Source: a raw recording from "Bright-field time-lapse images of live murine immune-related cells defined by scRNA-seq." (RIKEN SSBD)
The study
The depositors filmed single live mouse cells, then isolated each with an automated cell picker and profiled it by single-cell RNA sequencing, which gave its type. One set covers three cell lines (T cell, leukemia, hematopoietic progenitor), imaged as a mixture (inferred from the file name); another covers primary blood mononuclear cells.

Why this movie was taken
It is one recording of many, collected to pair label-free images with sequencing-defined cell types; it was not chosen for a particular event. This cell was assigned to the hematopoietic progenitor line. Greyscale bright field, Nikon Ti2-E inverted microscope, 20x objective, one focal plane. There is no reporter: brightness is optical contrast and depends on focus. There are 30 frames, 1 min apart, 0 to 29 min. The field is a 32 x 32 µm crop, apparently re-centred on the cell in each frame (inferred), so travel across the dish cannot be read. Frames were enlarged 4x (0.08 µm per pixel as shown) with fixed contrast; none were dropped or averaged. No treatment, stimulus or control is recorded; medium, temperature and substrate are unknown.

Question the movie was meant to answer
No specific question is recorded; what do this cell's outline, size and internal texture look like over 29 min, and do they change?

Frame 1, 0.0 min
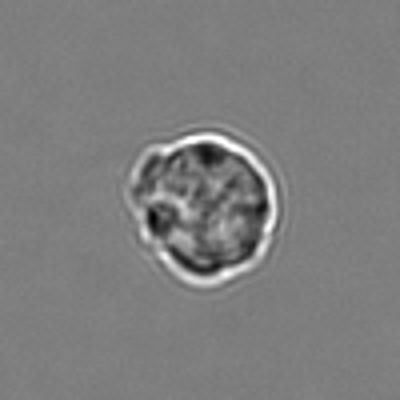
This is a single mouse blood-forming progenitor, a cell from a line that normally grows and divides without firmly attaching. In progenitors generally, a large nucleus fills much of the cell, surrounded by a thin layer of cytoplasm packed with mitochondria, vesicles and ribosomes. Beneath the membrane, an actin-myosin cortex holds the cell round against its internal pressure. Where that cortex weakens or detaches, cytoplasm can push out a bleb; where actin polymerises against the membrane, it can drive a protrusion instead. With no stimulus recorded, the series probes how the cell's surface and contents behave on their own over half an hour.

The cell now looks intact and mostly under even cortical tension: it is nearly round, about 11–12 µm across, with a sharp, continuous refractile edge. One flank breaks that symmetry, bulging outward as a low, broad lobe with a thinner, fainter border. It could be a bleb or a small actin-driven ruffle; its growth and retraction should help separate them. Beside the lobe's base lies a rounded, dense-looking body about 2–3 µm wide, possibly a vacuole or organelle cluster, or a surface fold. The rest of the interior is granular, but no nuclear boundary can be assigned with confidence in this single focal plane.

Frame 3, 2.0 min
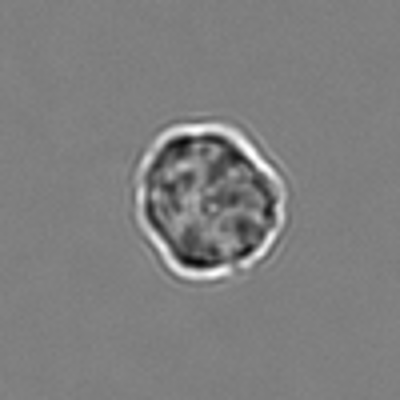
The progenitor is remodelling its surface on a scale of a minute or so, with no clear change in overall size. The lobe seen at the start no longer stands out by 1 min, when that flank is a broad shoulder continuous with the rest of the cell, and by 2 min a bright, continuous edge runs along it. Reassembled cortical actin, with myosin contracting it, could have drawn a bleb back in; a collapsing ruffle would fit this timing too, so the lobe's nature stays open.

The opposite flank now forms a low, blunt corner with a fainter, notched border, while flatter stretches make the outline more angular. This suggests that cortical tension is uneven and its weak or protruding sites shift. The dense body has also lost its distinct form, and much of the granular pattern is rearranged. A large roll across the dish is unlikely to explain this: the cell's centre shifted only about 0.3 µm in each minute, whereas rolling through a quarter turn would carry it 8 µm, and part of the coarse granular pattern kept its place from 1 to 2 min. Turning on the spot, organelle movement or a focus shift remain possible.

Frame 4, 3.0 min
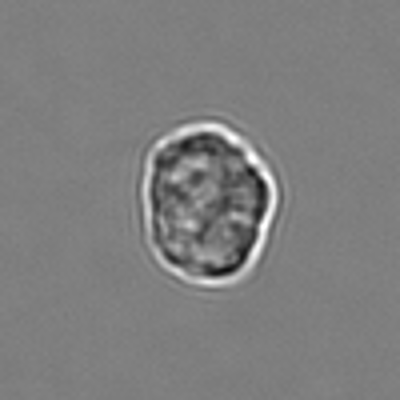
The progenitor has gone from slightly oval to a clearer oval within a minute, narrowing from about 10.7 to 10.2 µm across while lengthening from about 12.0 to 12.4 µm. Its projected area changes by only a few per cent, which points to a redistribution of contents rather than swelling or shrinkage. Uneven actomyosin contraction around its waist could squeeze cytoplasm toward both ends. A cell that was already oval could also look longer simply by tilting, and one focal plane cannot exclude that.

The blunt corner persists on the same flank, but its notched border has become smooth and the gap in the rim beside it has closed. This is consistent with the cortex re-forming under a small bleb or fold, although a slight shift in focus could also restore the edge. Just below the corner the flank is now slightly drawn in, so tension still seems uneven. The fine granules have rearranged and cannot be matched one to one, although the coarse pattern partly keeps its place, which weakly favours a real change of shape over a large turn.

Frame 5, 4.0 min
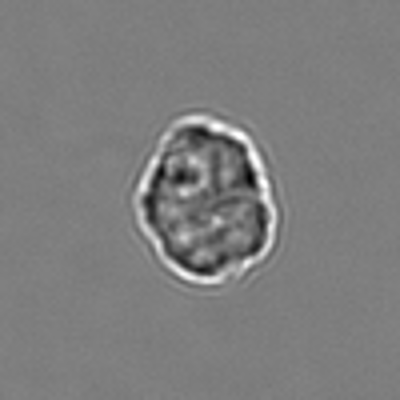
The progenitor's cortex is now unevenly loaded around much of its circumference, giving an angular oval that tapers at one end. It is still about 13 µm long but slightly wider, with no clear sign of a volume change. The smooth corner has given way to a lower, rounded shoulder on the same flank, and a new blunt corner has formed on the opposite flank. Such scattered changes would fit local shifts in actomyosin tension better than simple spinning in the image plane, though rolling out of plane remains possible.

Beneath the shoulder, the rim is notched and blurred, perhaps where a small bleb or fold meets the cell body. A thin curved line also runs inward from a shallow dent in the flank; it is probably a surface crease, though a nuclear edge is possible. Near the tapered end, a dark-centred body about 3 µm across has sharpened, possibly a vacuole or organelle cluster coming into focus. Nothing shows that it has newly formed.

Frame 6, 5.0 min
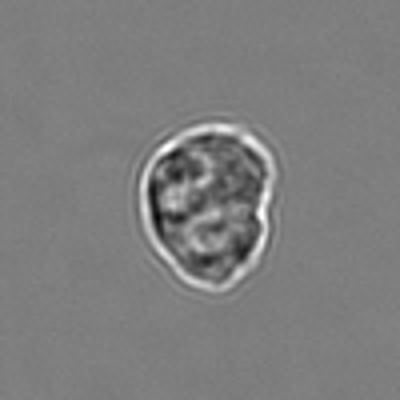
The progenitor has shifted its bulk toward the end that was tapered a minute ago: that end is now a broad dome, and the opposite end has narrowed to a blunt point. Length and width remain about 13 by 11 µm, so cytoplasm was probably redistributed by uneven cortical contraction, without clear swelling. A dark, roughly 3 µm body, now more divided, still lies near the same end. If it is the same structure, a large roll is less likely over this minute, though a small tilt remains possible.

The dent where the curved line met the flank has deepened, and the line itself is no longer distinct. This slightly favours a surface crease over a nuclear edge. Beside the dent, a shoulder bulges with a fainter rim and a thin line just inside it, perhaps cortex left beneath a small bleb, or simply a fold. Meanwhile, the notched rim has closed and the opposite flank's corner has smoothed, so these deformations remain short-lived and local.

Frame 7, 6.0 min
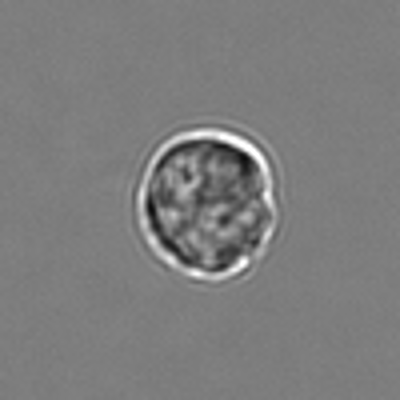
The progenitor has rounded up again, drawing its blunt point back into a smooth curve and shortening from roughly 13.5 to 12 µm while its width stays near 11 µm. Its outline covers slightly less area, but it may simply have become taller, so this is not evidence of volume loss. More even actomyosin tension over most of the cortex would produce this rounding; tilting of an oval cell remains an alternative.

One sector does not conform. On the indented flank, the earlier shoulder has flattened into the dome, and just below it a low bulge several micrometres wide now sits between two bright ends of the rim. Its border is thin and faint, as at the start, and granular contents reach close to it. Contraction elsewhere could be pushing cytoplasm out at a weakened patch of cortex as a shallow bleb, although a ruffle or fold would look similar. The dark body is now only a small spot, if it is the same structure, so it no longer helps exclude rolling.

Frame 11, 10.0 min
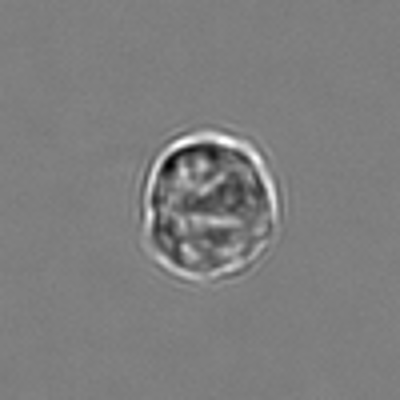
The progenitor completes another cycle of deformation and rounding, so its cortex still seems to build uneven tension and then relax. The low bulge loses its separate outline by 7 min beneath a brighter rim, as expected if cortex re-formed there, though rolling could also hide it. By 8 min several flanks have straightened between blunt corners, and at 9 min the cell is a roughly 13 µm long, angular oval. By 10 min it is again rounded, about 12 by 11 µm. Its profile now covers roughly 5–8% less area than at 6 min, which could mean a taller cell or a small focus change as easily as lost volume. Local actomyosin contraction followed by more even tension would fit this.

The interior now looks more ordered. An oblique streak seen at 9 min persists at 10 min in the same place, so the cell turned little in that minute. It is joined by a longer, nearly transverse bar about 5 µm long, with a darker zone between them; a fainter, shorter bar lay across the same region at 8 min but was not distinct at 9 min. These could be surface folds, a nuclear edge or cleft, or aligned organelles. The thinner rim at 10 min suggests a focus or height change may have revealed them, so they need not be new.

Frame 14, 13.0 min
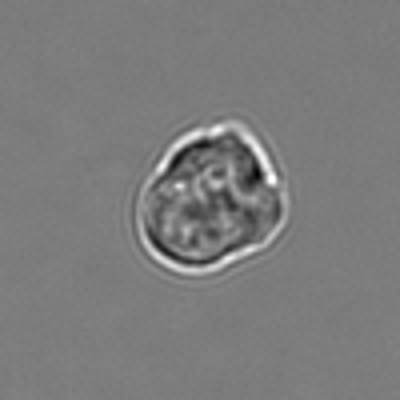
The progenitor is pushing out its clearest lobe so far, as expected if internal pressure drives cytoplasm through a weakened stretch of cortex. At 11 min the cell is still compact and slightly polygonal. By 12 min a bump about 3 µm wide emerges from one flank, and by 13 min a lobe there is nearly 5 µm wide at its base. Its thin, faint border starts abruptly where the bright rim ends, and granular contents extend into it. This broad, smooth form favours a bleb over a thin ruffle. Its timing is less typical: bleb expansion usually stops after about 10–30 s (PMC4632591), so a lobe present at 12 min and wider at 13 min may be a second bleb at the same weak site, or actin-driven spreading.

The flank below the lobe is drawn inward, the opposite flank bulges with a fainter rim, and a blunt corner has formed at one end, so tension is probably uneven in several places. A pale curved line at the lobe's base may be a fold or old cortex left behind. The bar and oblique streak vanished by 11 min, favouring a passing fold or focus effect over a stable nuclear cleft.

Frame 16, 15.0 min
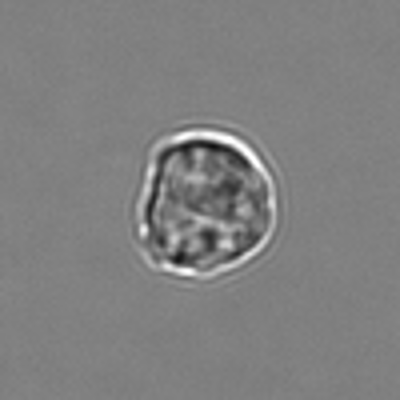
The progenitor reabsorbs its largest lobe within about two minutes, then opens a smaller weak site on the far side, about a third of the way round. At 14 min the lobe has merged into a blunt end of an angular, roughly 13 µm oval, and a bright rim runs around it without a break. By 15 min that flank is smoothly curved and the cell is back to about 12 by 11 µm. Cortical actin assembling under the bleb membrane, with myosin then contracting it, would produce this order, and its pace fits the 1–2 min over which blebs usually retract (PMC4632591), although rolling could also carry a lobe out of profile.

The new site is a low bulge about 3 µm wide with a thin, faint border between two bright rim ends, resembling the start of earlier lobes. Inside, a pale oblique line about 4–5 µm long now separates a finer-textured region from one with coarse, dense bodies. It resembles the 10 min bar in place and length, so it could be a recurring internal boundary such as a nuclear edge with organelles crowded beside it, or simply another fold.

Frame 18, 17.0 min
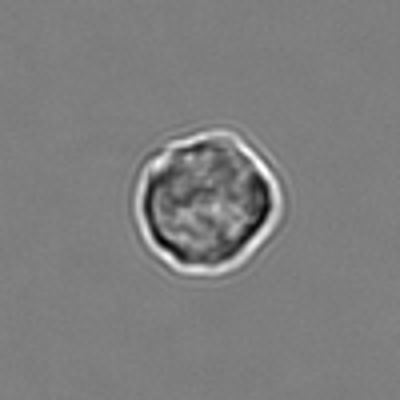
The progenitor seals one weak site and then another, while new deformations appear elsewhere, so local failure and repair of the cortex still fits. By 16 min a continuous rim runs across the small bulge seen at 15 min. On the far side of the cell, a shallow lobe about 5 µm wide now starts at an abrupt step and has a thinner border. By 17 min that flank has become a blunt corner with a thick rim, as expected if actin reassembled beneath a bleb and myosin tightened it, although rolling could also hide the lobe.

The cell ends as an angular polygon about 12 by 11 µm, its profile a few per cent smaller than a minute earlier, which a slightly taller cell would explain. A bright, blurred notch now interrupts its rim beside a flattened stretch, perhaps a fold or the edge of another small bleb.

The pale internal line is gone by 16 min and does not return at 17 min, so a passing fold or focus effect is at least as plausible as a nuclear boundary.

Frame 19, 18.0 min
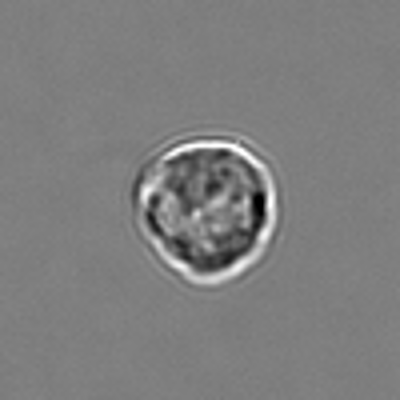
The progenitor lets the weak spot from 17 min widen while cortical tension evens out over much of the rest of its surface. The blurred notch has become a gap in the bright rim a little over 3 µm long, bounded outside only by a thin, faint edge, with a bright, thickened rim at one end. Growth at the same site favours a small bleb over a passing fold, probably as pressure lifts membrane from weakened cortex, although a ruffle or a tilted fold could look similar.

On the far side, the blunt corners have smoothed into a curve, as expected if local contraction relaxed. One end now bulges as a broad, thick-rimmed dome beside a slight inward dent, so tension is not yet uniform. The cell remains about 11.5 µm across, without clear swelling or shrinkage. Several small dense bodies now stand out inside, possibly vesicles or organelle clusters, but a focus change could have revealed them.

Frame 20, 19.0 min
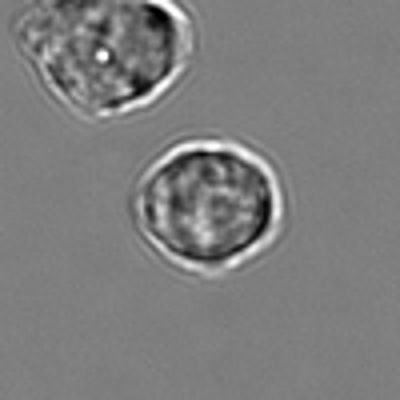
The progenitor closes its weak spot within a minute: a broad, bright rim now runs across the gap, as expected if actin reassembled under a small bleb and myosin drew it in, although a slight roll could also hide it. A narrower stretch of thin, faint rim remains at the blunt end just beside it. The domed end has drawn back to a low tip, leaving the cell about 11.5 by 10.7 µm; a small height change could explain that shortening without volume loss.

A second cell of unknown type, with a slightly larger profile, has come within about 4–5 µm, without visible contact. It was outside the field a minute ago, so it moved at least 9 µm, while the progenitor shifted only about 1.4 µm against the fixed background. The newcomer is therefore the traveller. Its pace is near the average of more than 10 µm/min for T cells in lymph nodes (PMC4865483), so it may be crawling. If the medium carried it instead, the progenitor must be held to the dish well enough to stay behind. The neighbour also has a faint-edged, granular lobe on one flank, so uneven surfaces are not unique to this progenitor.

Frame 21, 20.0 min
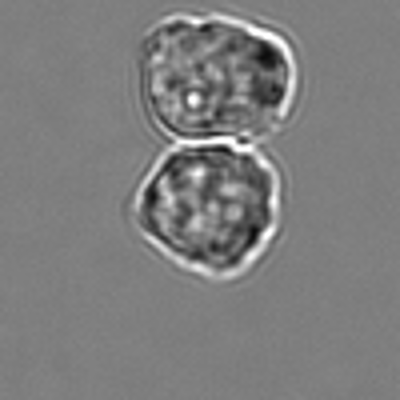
The progenitor and its neighbour now touch along a nearly straight border 5–6 µm long. Both surfaces are flattened there, so their cortices are yielding to each other. Adhesion molecules such as integrins may be holding them, but cells pressed together or slightly overlapping in height would look similar. The bright border is probably two refractile edges merging and says nothing about adhesion-protein enrichment. A small step with a dark spot near one end suggests a gap or fold, so the fit is incomplete.

The neighbour made most of the approach: its bright granule travelled about 6 µm over the background, while the progenitor shifted about 2 µm, bringing them 8 µm relative to each other. Its dark patches stayed on the same side, so it came without obvious rolling; crawling and drift both remain possible. Its faint-edged lobe has gone, leaving it about 12 by 10 µm, and a thin-rimmed bulge now sits beside the contact, possibly a new bleb. The progenitor, still about 11.5 µm across, has become polygonal even away from the contact, so its own uneven tension probably continues.

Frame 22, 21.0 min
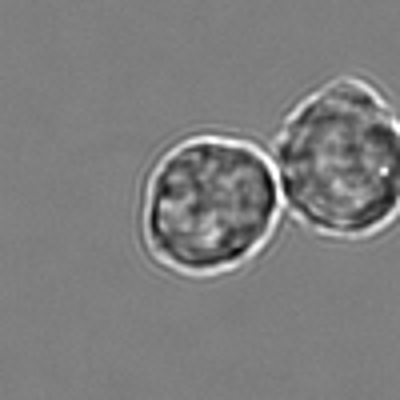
The progenitor relaxes back toward a sphere while its contact with the neighbour shifts and shrinks. Its polygonal corners have smoothed into an almost circular outline about 11 µm across with an unbroken rim, as expected if cortical tension evened out and flattening by the neighbour eased.

The neighbour has swung about 65–70° around the progenitor, some 12 µm in one minute, while the progenitor itself moved only about 1 µm, and the shared border is now only about 3–4 µm long. If its bright granule is the same one, it has gone from the contact-facing half to the far side. That argues against the pair turning as one rigid unit and favours the neighbour rolling or crawling around, or letting go and touching again between frames. Firm integrin adhesion is not needed; weak attachment or mere pressing together suffices. A cell that stays put while another slides around it may itself be lightly held by the dish.

The neighbour now ends in a blunt peak away from the contact, with a pale line beneath it. This could be a bleb above old cortex, a fold or an actin-driven protrusion.

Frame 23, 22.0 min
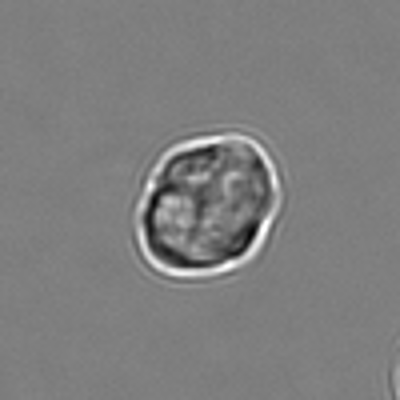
The progenitor and its neighbour have separated, leaving no visible tether and no lasting flattening of the progenitor's former contact side. Touching appears only at 20 and 21 min, so any adhesion was weak or quickly released, and the two cells may only have been pressed together. The neighbour moved at least 9 µm to leave view, while the progenitor shifted only about 0.5 µm, so it was not dragged along. A cell edge now enters the field from another direction; if it is the same cell, it travelled nearer 20 µm, fast for crawling but possible, or was carried by fluid that left the progenitor in place. It may also be a different cell.

The progenitor has lengthened from almost circular to an oval of about 12.5 by 11 µm, so its uneven cortical tension returns without the neighbour pressing on it. Much of its coarse interior pattern kept its place during this change, which favours true lengthening over a large roll. A small, faint-rimmed corner stands near the former contact, perhaps a weak cortical patch. Opposite, a dark line runs inward from a shallow notch beside a pale, rounded region, more likely a surface fold than a proven nuclear lobe.

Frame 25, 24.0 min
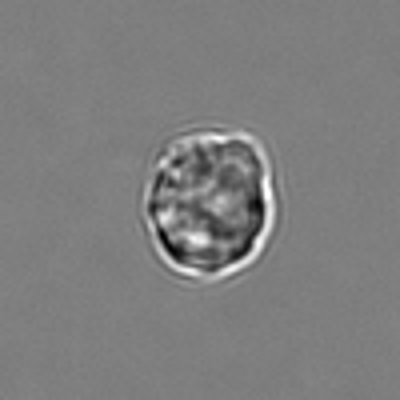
The progenitor opens and seals another weak site, now with no neighbour in view, so the earlier contact is not needed to sustain this activity. By 23 min the notch and small corner have smoothed away, and one end carries a shallow crescent 4–5 µm wide. Its border is faint, and it looks clear outside a dark, curved band, as if fluid had lifted membrane away from cortex before organelles followed. That favours a young bleb, though a thin ruffle or tilted edge could look similar. By 24 min a bright rim closes that end into a blunt point, consistent with cortex re-forming there. Part of the coarse interior pattern keeps its place meanwhile, so the crescent probably closed rather than being carried out of view by a large roll.

Near the opposite end, a low lobe 3–4 µm wide now bulges beside a notch, while the adjoining flank's rim breaks into small bright patches, perhaps membrane folds or tiny blebs. The cell is about 12 by 10 µm; its narrower profile could reflect greater height rather than volume loss. Coarser internal patches may be folds or organelle clusters brought into focus, so they do not establish new granules or cell damage.

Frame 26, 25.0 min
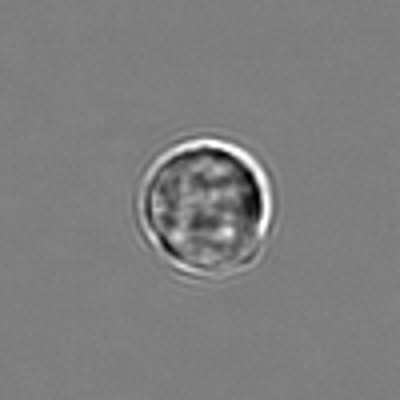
The progenitor rounds up within a minute while a new weak patch opens in its cortex, repeating the earlier cycle. Its low lobe and notch are gone, the patchy rim has become a smooth, continuous arc, and the cell has shortened from about 12 to 11 µm with its width still near 10 µm. More even actomyosin tension would do this. The slightly smaller profile probably means a taller cell rather than lost volume, though tilting could contribute.

Near the end that was sealed into a blunt point at 24 min, the bright rim now stops abruptly and a shallow bulge 4–5 µm wide continues with a thin, faint border. A pale curved line runs just inside it, perhaps old cortex left behind as pressure lifted the membrane; a fold or tilted ruffle remains possible. The fragmented patches beneath the opposite flank have vanished, which favours transient folds or small blebs over lasting surface damage.

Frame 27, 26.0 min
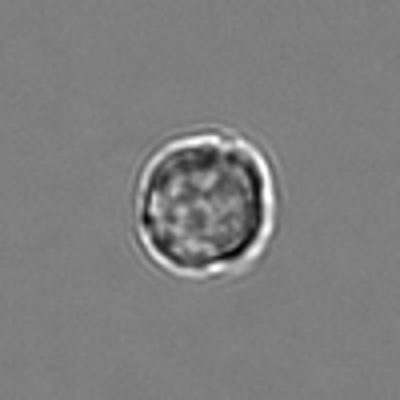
The progenitor closes most of the weak patch seen a minute ago, and a small new break appears about a third of the way round the cell, so the cycle of local cortical failure and repair continues. Where the shallow bulge had a faint border, a thick bright rim now runs along a straighter flank, and the curved line inside it is gone. Actin reassembling under a bleb, followed by myosin contraction, would produce this. The repair looks incomplete at one end, where the rim steps inward beside a blurred patch, perhaps leftover membrane or a fold.

The new break is a sharp notch 1–1.5 µm wide in a rim that was continuous at 25 min, with dark material beneath it and a faint smear just outside. It could be a surface crease or a very young bleb; whether it widens should help decide. The cell's profile has widened by roughly 12–15% in a minute, to about 11.5 by 10.5 µm, regaining what it had lost at 25 min; a taller cell settling flatter would do this without any gain in volume. The interior pattern has changed throughout, so turning on the spot could still have carried the old bulge out of profile and the notch into it.

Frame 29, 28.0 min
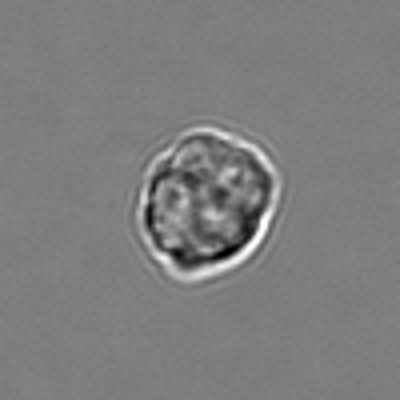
The progenitor's small notch at 26 min is followed by a broader deformation on the same side, which favours a young bleb over a static crease if the site is the same. By 27 min the rim near the notch is doubled across several micrometres, as if membrane had lifted from the cortex. By 28 min a dome about 4–5 µm wide stands at that end, with granular contents inside; its centre lies some 3 µm round from the doubled rim, so it may be a neighbouring bleb rather than the same one grown larger. Its rim is thinner but continuous, so cortex may already be re-forming. A pale curved line runs inward from a dent at its base, perhaps old cortex or a fold.

Almost opposite, the incomplete seal still ends in a bright step at 27 min, about 2–3 µm further around the edge, then disappears into a smooth, thick-rimmed flank. Cortex could have closed progressively along the gap, although the cell turning could also move the step. The adjoining end draws out into a blunt corner, making the cell a roughly 12.5 by 10.5 µm oval. Uneven actomyosin tension probably returned, without clear swelling.

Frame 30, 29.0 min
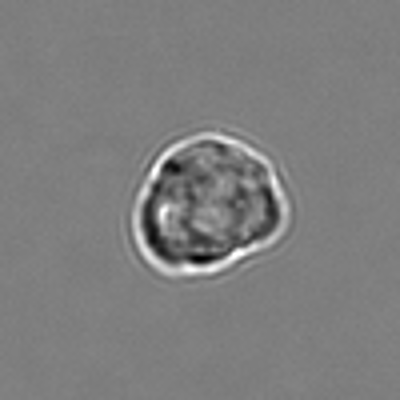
The progenitor draws its dome back in while another flank bulges out, so its surface is still being remodelled as recording ends. The dent and curved line at the dome's base are gone, and a bright rim runs continuously over a smooth arc, as expected if cortical actin and myosin pulled a bleb in. The blunt corner has broadened into a curve, while a new rounded shoulder 4–5 µm wide stands beside a slightly indented flank. Its rim is continuous, so it may be cytoplasm squeezed out by contraction nearby rather than bare bleb membrane. The long axis has swung by only about 30°, so the old corner is unlikely to have rotated into this place without further reshaping.

Over 29 min, the cell reshapes repeatedly without net growth, division, sustained elongation or breakdown, and stays within a patch about 3.5 µm wide. Its profile shrank by roughly 10% on average between about 17 and 27 min and has mostly recovered, probably through changing height. Cycles of cortical weakening and repair remain the likeliest account. With so little travel, rolling along the dish cannot have turned the cell far in one minute, but turning on the spot is unresolved, and the shuffling granules reveal no stable nucleus.

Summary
A progenitor's actin-myosin cortex normally balances the cell's internal pressure: where it weakens, cytoplasm can bulge out as a bleb, and re-formed, contracting cortex pulls it back. In other cells blebs expand for about 10–30 s and retract over 1–2 min (PMC4632591). This cell's behaviour mostly fits that cycle, although actin and myosin were not imaged and one frame a minute can miss whole expansions. A faint-bordered lobe present at 0 min was gone as a distinct form by 1 min. Further low bulges appeared at 6, 15, 18, 23 and 25 min, and a continuous rim replaced most of them within one or two minutes. The clearest lobe grew at 12–13 min, slowly for a single bleb, and merged into the cell by 14–15 min. Between these events the cell alternated between rounded forms (6, 10, 21 and 25 min) and angular or oval ones (3–5, 9, 14, 22 and 28 min). A neighbour touched it at 20–21 min and was gone from the contact by 22 min. A last dome at 28 min was drawn in by 29 min as another shoulder bulged. The cell stayed almost in place, moving about 1 µm and never more than 2.1 µm between frames, within a patch about 3.5 µm wide. Rolling along the dish could therefore turn it by only about 20° a minute; turning on the spot remains an alternative.

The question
The movie answers this partly. The outline clearly changes: nearly round with a lobe at 0 min, rounded with a low bulge at 6 min, broken by a rim gap at 18 min, oval at 22 min and shouldered at 29 min. The cell stays about 10–11 µm across and 10.5–13 µm long. Its profile area was on average about 10% smaller at 17–27 min than in the first ten minutes, then mostly recovered by 28–29 min; a taller, rounder cell would explain this, and volume is unknown because height was not measured. Internal texture stays granular and its fine pattern changes almost every minute, but the coarse pattern partly kept its place over several intervals (1–3, 4–5, 8–10, 21–22 and 23–24 min). Lines and dense bodies come and go, and no nucleus can be assigned. One focal plane cannot separate organelle movement from turning or focus change, so the interior is answered least well.

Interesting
1. Weak sites keep appearing at new places as old ones close. Sealing one site might raise pressure that opens another, but the spacing between successive sites varies and there are too few to show a rule. Dim rim stretches favour one side of the cell; the neighbour's rim was dim on the same side at 20 min, so uneven lighting probably contributes, and a faint border alone does not prove bare membrane. Another progenitor of the set shows similar corners, bumps and faint crescents, so the activity is not peculiar to this cell. Faster three-dimensional imaging of labelled membrane, F-actin and myosin, with and without myosin inhibition, would test it.

2. The neighbour moved about 6–12 µm a minute while the progenitor barely moved. Contact flattened both surfaces, yet ended within about two minutes without a visible tether, and shape changes continued afterwards. Adhesion between them was probably weak or absent; the progenitor may be lightly held by the dish, or the neighbour was crawling. Confidence is high for the brief contact and for which cell travelled, low for the mechanism. Tracking uncropped fields, with integrin blocking and a flow control, would help.

3. Pale or dark lines crossed the interior at 4, 8–10, 15 and 22 min and then vanished. They could be surface folds, serving as spare membrane for bulges, or nuclear edges; I lean weakly toward folds. Membrane and DNA dyes imaged through several focal planes would decide.

